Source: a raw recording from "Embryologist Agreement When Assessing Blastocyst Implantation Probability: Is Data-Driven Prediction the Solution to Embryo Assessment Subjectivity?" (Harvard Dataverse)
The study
The deposit holds transmitted-light time-lapse recordings, each of one human IVF embryo in a microwell. Its spreadsheets show that embryologists and a model graded the videos for implantation probability, and that three embryologists gave morphology scores. There are no treatment or control groups; this embryo's grades and outcome are not given.

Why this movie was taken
It is one recording of the collection, not chosen for what it shows, and may be uneventful. One living embryo lies in a round well of a time-lapse incubator (EmbryoScope-type, inferred). Grey is label-free transmitted light at one focal plane, so parts out of focus may be missed; the large ring is the well wall. No stimulus or treatment is recorded; insemination method and culture conditions are unknown. There are 478 frames, about 15 min apart (slightly uneven), from 0.3 to 119.6 h on the instrument's clock; frame 100 = 25.0 h, 200 = 50.1 h, 300 = 75.2 h, 400 = 100.1 h. Clock zero is not stated (inferred: insemination). Pixel size is not recorded. Made from a compressed MP4, shrunk, labels blanked, one fixed linear contrast, no registration; abrupt whole-field changes of position, focus or brightness are probably from the instrument or dish handling.

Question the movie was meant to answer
What visible changes, if any, does this embryo go through during the recording, and when does each occur?

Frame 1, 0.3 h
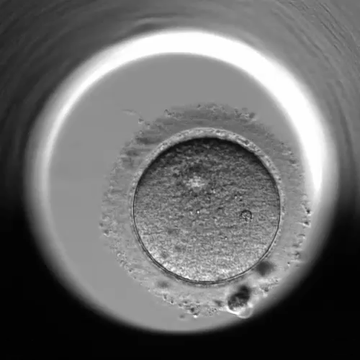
This is a single human egg, probably just inseminated, still one undivided cell with stored maternal mRNA, proteins and mitochondria to run its first days. The granular ooplasm nearly fills the space inside the zona pellucida, the glycoprotein coat that forms the broad pale halo around it. A narrow, granular perivitelline gap shows along one side, and cell remnants cling to the coat's outer surface, probably leftover corona cells from incomplete stripping.

In human fertilization generally, sperm-triggered calcium oscillations release the egg from metaphase II arrest. It extrudes a second polar body, forms two pronuclei, and cleaves at about a day. Embryonic genome activation around the 4- to 8-cell stage then supports compaction and blastocyst formation by about day 5. The recording tests whether and when this embryo reaches these steps, without any treatment.

No pronuclei or cleavage furrow is visible. A single soft, bright body lies off centre over the ooplasm. It is probably the first polar body, above or below the focal plane, which would make this a metaphase II egg; locally clustered organelles could look similar. A small ring-shaped inclusion elsewhere is much too small for a typical pronucleus and is probably a vacuole or refractile body. An egg this soon after insemination would look like this, but so would an unfertilized one. A nearly bare egg this early would fit ICSI, if clock zero is insemination.

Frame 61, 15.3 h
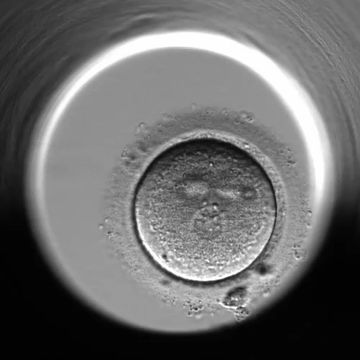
The egg has been activated and probably fertilized, and by 15.3 h it is a zygote with two pronuclei lying together. By 2.6 h a second soft, bright body lies beside the first. The pair stays blurred, so these are probably polar bodies above or below the focal plane, the newer one released as meiosis II finished; extrusion averages about 3.5 h after ICSI in other embryos (PMC8666403). The ooplasm also shrinks slightly, as activated eggs often do, though focus shifts too.

By 9.6 h a faint rounded outline, the first pronucleus, appears near the centre. By about 12 h a second, smaller one is visible beside the polar bodies, probably the female, since it forms from the chromosomes left by meiosis II. It moves inward and touches the first by about 13.6 h, and by 15.1 h each holds small, sharp bodies, probably nucleolar precursors. In rhesus zygotes the female pronucleus likewise forms near the second polar body and travels along sperm-aster microtubules to the male (PMC6814755). Organelles also withdraw from the cortex, leaving a paler rim from about 10 h, consistent with microtubule-driven transport inward. The envelopes seem intact and no furrow has formed, so first mitosis lies ahead.

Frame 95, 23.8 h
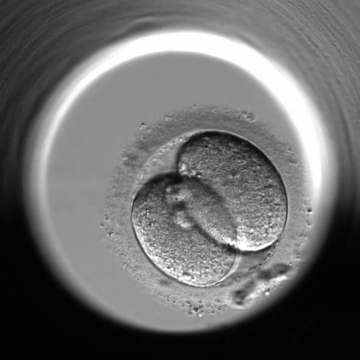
The zygote completes its first mitosis and becomes a two-cell embryo. From about 16 to 18 h the nucleolar precursor bodies of both pronuclei line up along their shared border, and at 19.6 h the two outlines still touch, supporting normal fertilization. The bodies dim at 20.3–20.6 h, and by 20.8 h both pronuclei have vanished along with the paler cortical rim. The envelopes have probably broken down as CDK1–cyclin B rose, and organelles have spread back outward as the microtubules reorganized into a spindle. The spindle and chromosomes are not visible here.

The cell is still round at 23.1 h. At 23.3 h it has stretched and furrows cut in from opposite sides, and by 23.6 h there are two cells, so cytokinesis takes about half an hour and follows pronuclear loss by about 2.5 h. In other zygotes an actomyosin ring, positioned by the spindle, makes this cut. The blastomeres look similar in size, with a lens-shaped overlap where they are stacked in view, and only a few tiny bodies, perhaps fragments, sit at the cleft. The two soft bodies lie beside the division plane, fitting polar bodies. No daughter nuclei are discernible yet.

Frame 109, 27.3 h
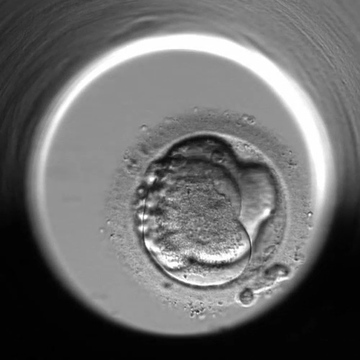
The embryo is still reshaping after its first cleavage instead of settling into two smooth blastomeres. From 23.8 to 25.1 h one blastomere slides further across the other, and small bodies multiply along the cleft, then lie against the zona. These are probably cytoplasmic fragments pinched from an overactive cortex, and the two polar bodies can no longer be told apart among them.

From 25.3 h the overlying blastomere is deeply indented and lobed. The indentations shift between frames, and by 27.3 h it has pulled in from part of the zona, leaving a smooth, nearly granule-free bulge. Uneven actomyosin contraction would do this, pushing clear cytoplasm into regions of weaker cortex. The other cell also has a paler rim, so organelles may again be moving inward.

An early second division, direct cleavage to three cells, could also produce these notches, but no furrow has stayed in place and the overlap hides boundaries. I still count two cells, provisionally, with no nuclei discernible.

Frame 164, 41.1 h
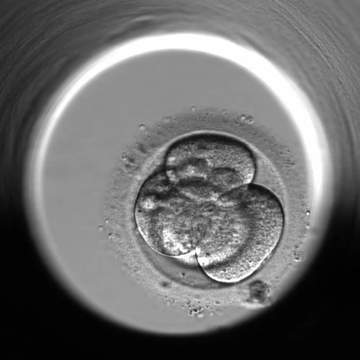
The embryo calms its cortex, then both blastomeres divide almost together, taking it from two to probably four cells by 34.3–34.6 h. By 28.6 h the lobes and clear bulge are gone, leaving one smooth round outline with a few rounded fragments beside it, so contractile tension has probably evened out. The outline is probably two blastomeres stacked along the line of sight.

From about 28.8 h a faint rounded patch lies near its centre with granules streaming radially around it, probably a nucleus. By 32.1 h the patch is gone and the cytoplasm is evenly granular, so the nuclear envelope has probably broken down, about two hours before division. At 34.1 h notches cut in from several sides at once, and by 34.6 h an upper and a lower pair of outlines fill the zona. This fits two stacked cells dividing in near synchrony and argues against the direct cleavage to three cells I considered, or a fused pair.

From 35 to 37 h the daughters become lobed again, some with small clear bulges. By 41.1 h they settle into a rounded, probably tetrahedral cluster with few fragments visible. Oval bodies near the top cell could be nuclei, fragments or polar bodies.

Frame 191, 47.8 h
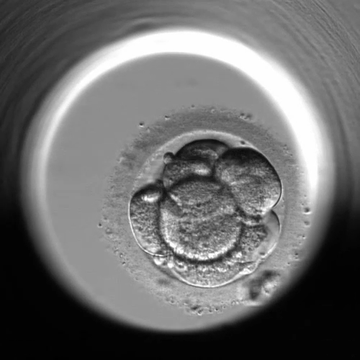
The embryo has entered its third round of cleavage, and its blastomeres divide one after another, taking it from four to probably six cells. After a quiet stretch through 44.3 h, the cell on one flank is replaced by two by 45.6 h, and the neighbour at the top splits between 46.8 and 47.8 h. The left and large central cells seem undivided; a faint arc across the central one could be an overlapping edge or an early furrow. This is about 11–13 h after the second round, a plausible interval for DNA replication and another mitosis.

The flank daughters repeat the unrest seen after first cleavage. They become lobed with granule-free margins, and small fragments gather nearby, probably because cortical actomyosin contracts unevenly as cytokinesis ends. By 47.8 h they are flattened around the central cell, hiding their shared boundary.

One oval body beside the top cell persists through its division, so it is probably a polar body or fragment rather than a nucleus.

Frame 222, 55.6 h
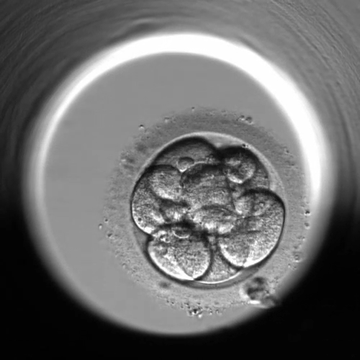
The embryo has probably finished its third round of cleavage and is now at about eight cells, although overlap makes the count uncertain. The faint arc I noted across the large central cell deepens at 48.3–48.8 h into a boundary between an upper and a lower part, so it was probably an early furrow. By 49.3 h two rounded outlines lie side by side where that cell was. The left cell's outline is also replaced by two by 49.1 h, so the last two undivided cells probably split within about an hour of each other.

Cleavage again stirs up the cortex: from 49.1 to 50.3 h the upper cells are lobed, with granule-free bulges, and small bodies collect against the zona. By 53.1 h most margins are smooth and the cells shift more slowly. Fewer small bodies are then visible; they may have been resorbed or hidden. Some small round outlines remain that could be fragments or unusually small blastomeres.

Through 55.6 h the cells stay rounded with deep clefts, so compaction, which depends on E-cadherin adhesion and cortical tension, has not begun. Genome activation is expected around now but cannot be seen here.

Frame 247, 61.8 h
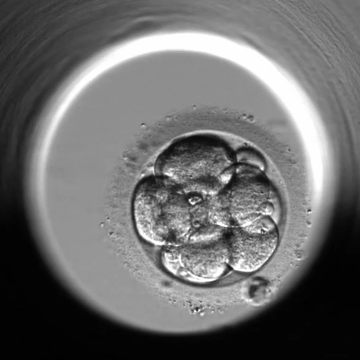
The embryo has probably begun its fourth round of cleavage, with one blastomere dividing ahead of the others. Until 60.1 h the cells mainly slide and repack: the two lower ones close the gap between them, and their outlines stay smooth. Between 60.1 and 60.3 h the large cell on the lower flank is replaced by two overlapping outlines. They are notched by 60.8 h, with tiny bodies against the zona, and by 61.8 h two rounded cells meet there. So quick a replacement of one outline by two makes division more likely than a neighbour rolling into view. It comes roughly 11–15 h after the third round, enough for another cycle, and makes nine cells or slightly more.

The cortex is again unsettled. A smooth, granule-poor bulge appears beside the top cell at 61.8 h, probably a bleb or fragment, or the edge of the displaced upper-flank cell. A small refractile body between the central cells is probably a trapped fragment.

Deep clefts and distinct outlines persist, so sustained compaction has not begun.

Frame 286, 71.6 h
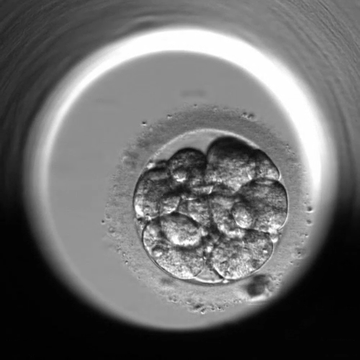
The embryo is continuing its fourth round of cleavage, with blastomeres dividing out of step and becoming smaller within the same zona. By 65.1–66.8 h two stacked outlines replace the single top one, so that cell has probably divided, and the lower flank shows more overlapping outlines. After a quieter stretch to 68.3 h, change speeds up: by 69.8 h a small rounded cell stands out at the upper left and another near the centre, and by 71.6 h several more small outlines appear. I estimate ten to fourteen cells, though some may be fragments or neighbours shifting into view.

The bulge beside the top cell persists as a rounded, granular body, so it is more likely a small blastomere or large fragment than a transient bleb.

At 71.6 h the lower cells press against the zona, but outlines and upper clefts remain distinct. Sustained compaction is still not evident; tight adhesion probably awaits the end of these divisions, since dividing cells tend to round up.

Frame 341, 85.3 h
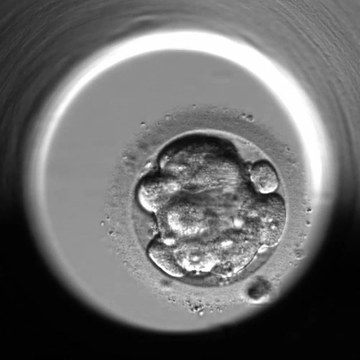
The embryo has begun compacting, its blastomeres changing from separate spheres into a tightly joined mass. Until 76.1 h it mostly repacks, with more small outlines and fragments suggesting that the fourth round of cleavage is finishing. Boundaries among the left-central cells then start to blur at 78.3–80.8 h, and the lower cells join by 83.1 h. The fastest change follows: by 85.3 h most boundaries have faded and the mass has pulled away from parts of the zona, a withdrawal that blur alone would not explain.

In human embryos generally, rising actomyosin tension at the outer cortex, with E-cadherin anchoring the contacts, flattens cells together. That probably drives this too, though neither is visible here.

Compaction is incomplete. A small round body at the upper right, probably the one noted beside the top cell, stays outside, and cells on both flanks and the lower left still bulge. They may join later or remain excluded. Cells can no longer be counted reliably, and no blastocoel is evident.

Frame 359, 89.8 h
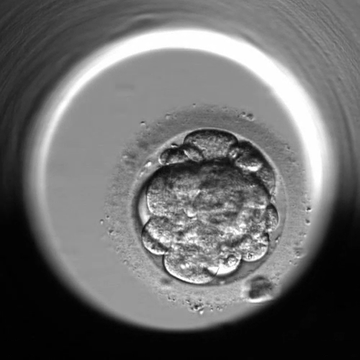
The embryo keeps compacting, but unevenly: a central core tightens while some cells are left outside it and others bulge again. From 86.8 to 88.3 h boundaries in the core fade further. At 88.6 h, within one 15 min step, its upper edge drops away from the zona, leaving an oval cell and several smaller bodies there. On the left a cell spreads along the zona as a pale crescent outside the core. Weak adhesion or mistimed division could exclude such cells; chromosomal errors, often proposed for excluded human cells, cannot be judged here.

The right-flank cell, broad with a clear boundary at 86.3 h, becomes smaller and ragged by 86.6 h and is a rounded cell beside fragments by 87.3 h. It has probably divided or shed cytoplasm, although rotation could hide part of it.

By 89.8 h the lower margin is scalloped into rounded cells, more so than at 89.1 h. Mitotic rounding in a fifth cleavage round, or a temporary loosening of contacts, could explain this. The embryo is thus a partially compacted morula, with no convincing blastocoel.

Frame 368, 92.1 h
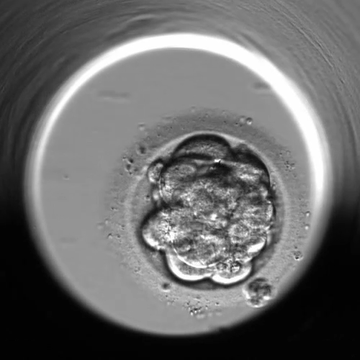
The embryo's compaction has stalled and partly reversed, with cells regaining their own outlines instead of merging into one smooth mass. From 89.8 to 90.6 h the core spreads back toward the upper-left zona, while its right flank withdraws by roughly a sixth of the radius, so the mass is changing shape and not simply loosening everywhere. Clefts sharpen around the lower-left cell and between the two bottom cells. These bulges last through 91.3 h, so they are not brief flicker. Single mitotic roundings usually pass within about an hour, so this favours loosened contacts, or daughters from staggered fifth-round divisions that have not yet flattened again. Lower cortical tension or weaker cadherin adhesion could underlie it, but neither is visible. In other human embryos about 60% of morulae loosen and recompact at least once (PMC9883889).

At 91.8 h more rounded outlines appear inside the mass, including a smooth arc near the bottom. Focus jumps then, so these are probably cells at another depth rather than new divisions, and I would not call the arc a blastocoel. The oval cell and small bodies at the top remain outside the core. A small ring-like inclusion in a bottom cell persists, probably a vacuole or engulfed fragment.

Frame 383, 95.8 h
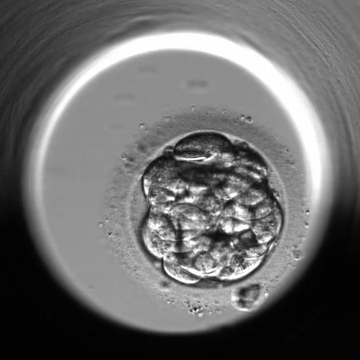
The embryo is probably starting to cavitate, collecting fluid between cells as its outer layer begins to seal. At 92.8–93.3 h a smooth curve borders a rounded core with cells bulging outside it, so the arc I noted near the bottom was probably part of this core edge. From 93.8 h sharp cell boundaries spread through the interior. By 95.3–95.8 h the mass is broader, fills more of the zona, and has a smoother right margin, with angular light and dark gaps between cells.

In other embryos, Na⁺/K⁺-ATPase in the outer cells drives salt and water inward behind tight junctions, and small pockets merge into a blastocoel. Continued loosening of contacts or a focus change could also sharpen the boundaries, but neither so readily explains the broadening. No single cavity is convincing yet.

A left-flank bulge appears at 92.8 h and broadens against the zona. The lower-left cell narrows to a wedge by 93.3 h, then spreads again. The oval top cell stays outside, and the zona has not visibly thinned.

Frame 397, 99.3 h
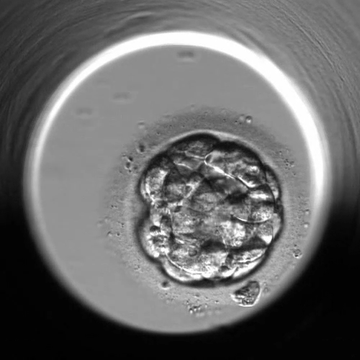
The embryo is probably gathering fluid between its cells and already losing some of it, while they sort into an outer layer and an inner mass. At 96.3 h a pale, smooth-edged rounded area appears right of centre, and it lasts to 97.1 h. By 97.3 h, within one 15 min step, the area has lost its edge and the whole mass has shrunk by roughly 5% in diameter, drawing in at the top, left and bottom while the zona stays in place. An early fluid pocket draining would explain both changes; a rounded cell leaving focus would not shrink the embryo.

The mass then spreads again, and its scalloped outline smooths by 99.3 h as cells press against the zona, though a left cleft persists. The top cell, which I described as outside, now lies flatter, and thin sharp boundaries meet beneath it by 98.8 h. It has probably been drawn into the outer layer, where sealing junctions would help retain fluid; those junctions cannot be identified here.

Small round bodies gather in the left-flank cells from 97.1 h, probably vacuoles or trapped fragments. No stable single cavity has formed, and the zona shows no clear thinning, so substantial expansion has not begun.

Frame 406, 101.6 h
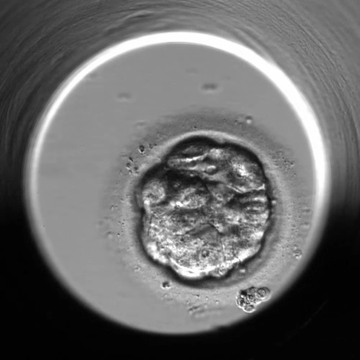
The embryo probably fills with fluid and then abruptly loses some of it, in a second and larger contraction. From 99.8 to 101.3 h its outer cells spread along the zona: the left cleft closes by 100.3 h and the outline becomes nearly a smooth circle. Inside, straight, sharp boundaries and angular dark gaps appear, especially toward the right flank, as if fluid pockets were pulling cells apart and stretching them.

Within about 15 min, by 101.6 h, the mass shrinks away from the right and lower zona, which stays in place. It narrows by roughly a tenth, perhaps a quarter in volume, short of the 50% loss used to define blastocyst collapse (PMC6993169). The margin becomes scalloped again and the interior denser and more granular. Leakage through immature tight junctions, actomyosin contraction, or both could expel fluid this fast; a burst of compaction alone is less likely. This strengthens the case for cavitation, though I still see no single blastocoel.

Outside the zona, the attached remnant, probably a corona cell, becomes a cluster of round bodies by 101.3 h, suggesting blebbing as it dies.

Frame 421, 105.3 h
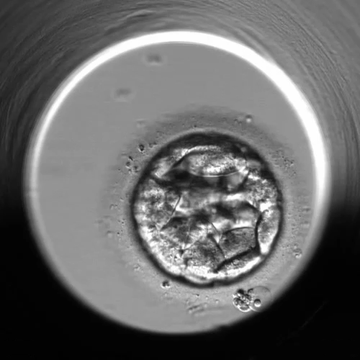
The embryo contracts a little further, then refills, which makes cavitation the best reading so far. The right flank, already off the zona, stays drawn in to 103.1 h and becomes lumpy, with small rounded cells or blebs. Between 102.6 and 103.3 h the left and upper margins withdraw too, so the first contraction is followed by another. The right side then spreads from 103.3 h and the left between 104.1 and 104.8 h, and by 105.3 h the mass is a smooth circle pressed against the zona.

Loosened contacts alone would not readily smooth and seal this margin. More likely, leaks closed and ion pumping by the outer cells drew water in again. Angular gaps open among the lower-right cells from 104.8 h, leaving a thin outer cell and polygonal neighbours apparently stretched between contacts. A clearer band crosses the centre, but cells still bridge the interior, so these are probably several pockets rather than one blastocoel. No inner cell mass is distinguishable, and the zona has not clearly thinned.

Outside, one body of the dying remnant swells into a pale vesicle, probably because its membrane is failing.

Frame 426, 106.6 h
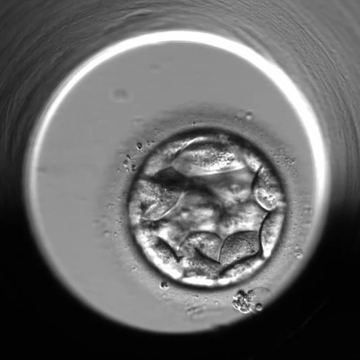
The embryo now looks like an early blastocyst, its separate fluid pockets apparently merging into one main blastocoel. At 105.3 h cells still bridge the interior. By 105.8 h most of those sharp boundaries have gone from the middle, and by 106.6 h clear, curved cell edges face a broad central space. The blurred texture within it is probably cells of the wall above or below focus, although some bridges may remain there.

Pressure from continued ion and water transport probably drives this. The outer cells flatten into thin crescents along the right and lower flanks, as expected of trophectoderm, and the top cell stretches into a long lens. The embryo widens steadily by roughly 7%, or nearly a quarter in volume if spherical, pushing the zona's inner edge outward. Remnants on its outer surface move less, so the zona may be starting to thin.

Two domed cells project inward from the lower wall, with thin cells beneath them. They could belong to an inner cell mass, but no compact cluster is established.

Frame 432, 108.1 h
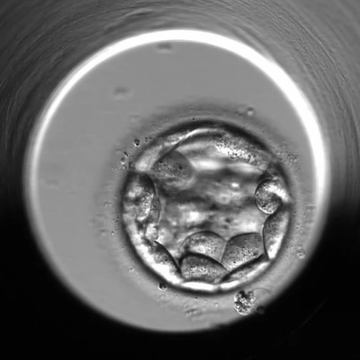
The blastocoel keeps filling, and the embryo is now expanding as a blastocyst. It widens steadily by about 8% in 1.5 h, roughly a quarter in volume if spherical, at much the same rate as in the hour before and with no contraction. Its wall is therefore probably well sealed, with ion pumping outpacing leakage. The zona's inner edge moves out further than the remnants on its surface, strengthening the case that it is thinning.

Stretching and lost contacts rearrange the wall. At 106.6 h a left-flank cell reaches into the cavity beside a dark neighbour; by 107.1 h they are two separate rounded cells. A contact probably gave way, though a late division is possible. The left one then flattens along the zona. The long top cell thins against the zona by 107.1 h, while the right-flank cell rounds up by 107.6 h, perhaps for mitosis or because its contacts loosened.

The two domed lower cells persist, and a third outline sharpens beside them by 108.1 h. This makes them a better inner cell mass candidate, but still a loose one.

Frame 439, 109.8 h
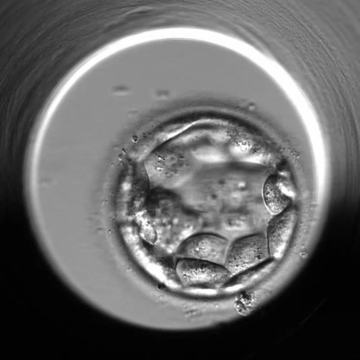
The blastocoel keeps filling without a collapse, and the embryo is now a steadily expanding blastocyst. It widens by about another 7% in 1.7 h, roughly a fifth to a quarter in volume if spherical, so fluid transport still outpaces leakage. The zona's inner edge again approaches the remnants on its outer surface, consistent with continued thinning.

Pressure is probably stretching the rounded cells back into the wall. The dark upper-left cell stays domed to 108.8 h, then its edge softens, and by 109.8 h it is broad and spread out, with a faint central ring that could be a nucleus. The right-flank cell also flattens into a D shape against the zona without dividing, which weakens my mitosis suggestion and favours temporarily loosened contacts.

The three lower cells keep their contacts but do not pack closer, so they remain only a candidate inner cell mass. A blurred granular patch sharpens beside them from 109.3 h, possibly inner cells or wall out of focus. Outside the zona, the dying remnant's pale vesicle is gone by 109.3 h, probably burst.

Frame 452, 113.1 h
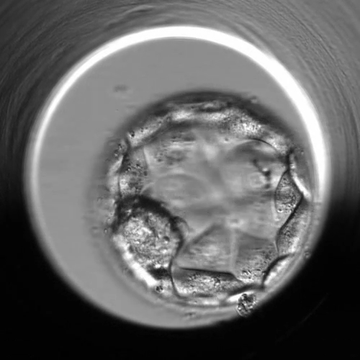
The embryo has become an expanded blastocyst with what is now a convincing inner cell mass. The granular patch on the lower-left wall draws its cells together: an oval cell is still distinct within it at 111.3 h, but by 113.1 h inner boundaries have faded into one rounded, sharp-edged cluster. Tightening cell contacts probably drive this, though a shift into focus adds to the sharpness.

The three lower cells I favoured as inner cell mass were probably trophectoderm: from 112.1 h their domes flatten into angular, tightly joined wall cells. The right-flank cell also flattens, and pale boundaries between broad, thin cells appear across the cavity, probably the wall seen face-on.

The embryo widens by roughly 12–14% in 3.3 h, about 40–50% in volume if spherical, without collapse, and the zona looks thinner. A small vesicle beside the cluster, seen from 110.8 h, was probably a bleb or fragment; it is out of focus at 113.1 h and need not have been lost. No hatching is visible.

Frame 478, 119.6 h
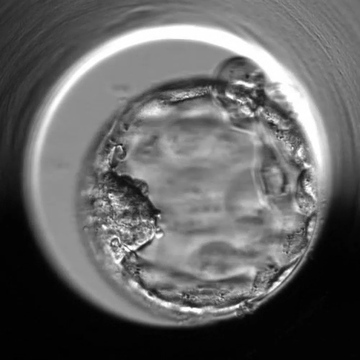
The blastocyst has begun to hatch, with trophectoderm probably pushing out through a local breach in the zona. The outline is smooth at 117.3 h. By 117.6 h wall cells bulge outward at the upper right, and by 117.8 h a small round body protrudes beyond the zona. It enlarges slowly, and by 119.6 h it is granular and joined to crumpled cells at the zona. Blastocoel pressure on the thinned zona, perhaps helped by trophectoderm proteases, would do this; whether the zona was opened artificially is unrecorded. A swelling outside remnant is less likely.

The embryo widens by roughly 12%, nearly all of it by about 117.5 h, and then stops growing as the bulge emerges, perhaps because the breach relieves pressure. Growth also slows between 114 and 115 h while lower wall cells round up and one outline becomes two, possibly a division; they then flatten into a thin layer. No collapse occurs.

The inner cell mass stays compact, but shifts up the wall and is flatter by 119.6 h, probably because the wall beneath it stretches. Small bodies bud from its surface from 116–117 h, probably blebs or apoptotic fragments. The recording ends with hatching only begun.

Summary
The embryo runs first on maternal supplies, dividing within a fixed zona, then joins its cells into an epithelium that pumps fluid inward. Two pronuclei, together by about 14–15 h, had vanished by 20.8 h; the zygote furrowed at 23.3 h and was two cells by 23.6 h. Both blastomeres divided almost together at 34.1 h, giving probably four cells by 34.6 h. Staggered divisions then gave about eight by 50–56 h and probably more than ten by about 72 h. Boundaries blurred from 78 h as blastomeres compacted, fastest at 83–85 h, then partly re-emerged around 90–92 h.

Fluid probably began collecting from about 95 h. The embryo contracted abruptly at 97.3 h and more strongly at 101.6 h, refilled by 105.3 h and held one main blastocoel by 106.6 h. It then widened by roughly half, three- to fourfold in volume if spherical, while outer cells flattened as trophectoderm. An inner cell mass was convincing by 113.1 h. Probable hatching was visible from 117.6 h, when widening stopped. Junctions, ion pumps, actomyosin and genome activation were inferred from other work.

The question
The movie answers this largely but not completely. It clearly shows two pronuclei and their loss (by 15.1 and 20.8 h), first cleavage (23.3–23.6 h), compaction (78–85 h), contraction and refilling (101.3–105.3 h), and blastocoel expansion (106.6 h onward). The second cleavage at 34.1 h is clear as an event, with four cells probable. The inner cell mass at 113.1 h is convincing by shape, though cell identity is unmarked. Hatching from 117.6 h is probable.

Cell counts after the second cleavage are provisional because blastomeres overlap in one focal plane, and the start of cavitation is uncertain within about 95–101 h. Polar bodies are probable only. The movie cannot show ploidy, implantation potential or molecular causes.

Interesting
1. The blastomere cortex became lobed, with granule-free bulges, after first cleavage (25.3–27.6 h), then smoothed by 28.6 h; similar unrest followed later divisions. Uneven actomyosin tension may shed fragments that are later resorbed. The shape change is certain; its cause and the fragments' fate are not. Live actin and membrane imaging in several planes, in donated embryos, could test this.

2. The top cell stayed outside the compacting core from about 88.6 h, but flattened into the wall by 99–107 h. Exclusion may therefore be reversible. I am moderately sure it is the same cell. Three-dimensional lineage tracking, followed by single-cell sequencing, could test its identity and any chromosomal error.

3. Contractions at 97.3 and 101.6 h, with a further one near 103 h, came before a single blastocoel was visible, and the cavity then grew from 105.3 h without another. The first coincided with loss of a pale rounded area, as if a pocket drained. They were partial, short of the 50% volume loss used to define collapse (PMC6993169). Leaking junctions may have resealed. The shrinkage is clear; leakage versus contraction is unresolved. Dye-permeability assays, or myosin and Na⁺/K⁺-ATPase inhibition, could separate them.

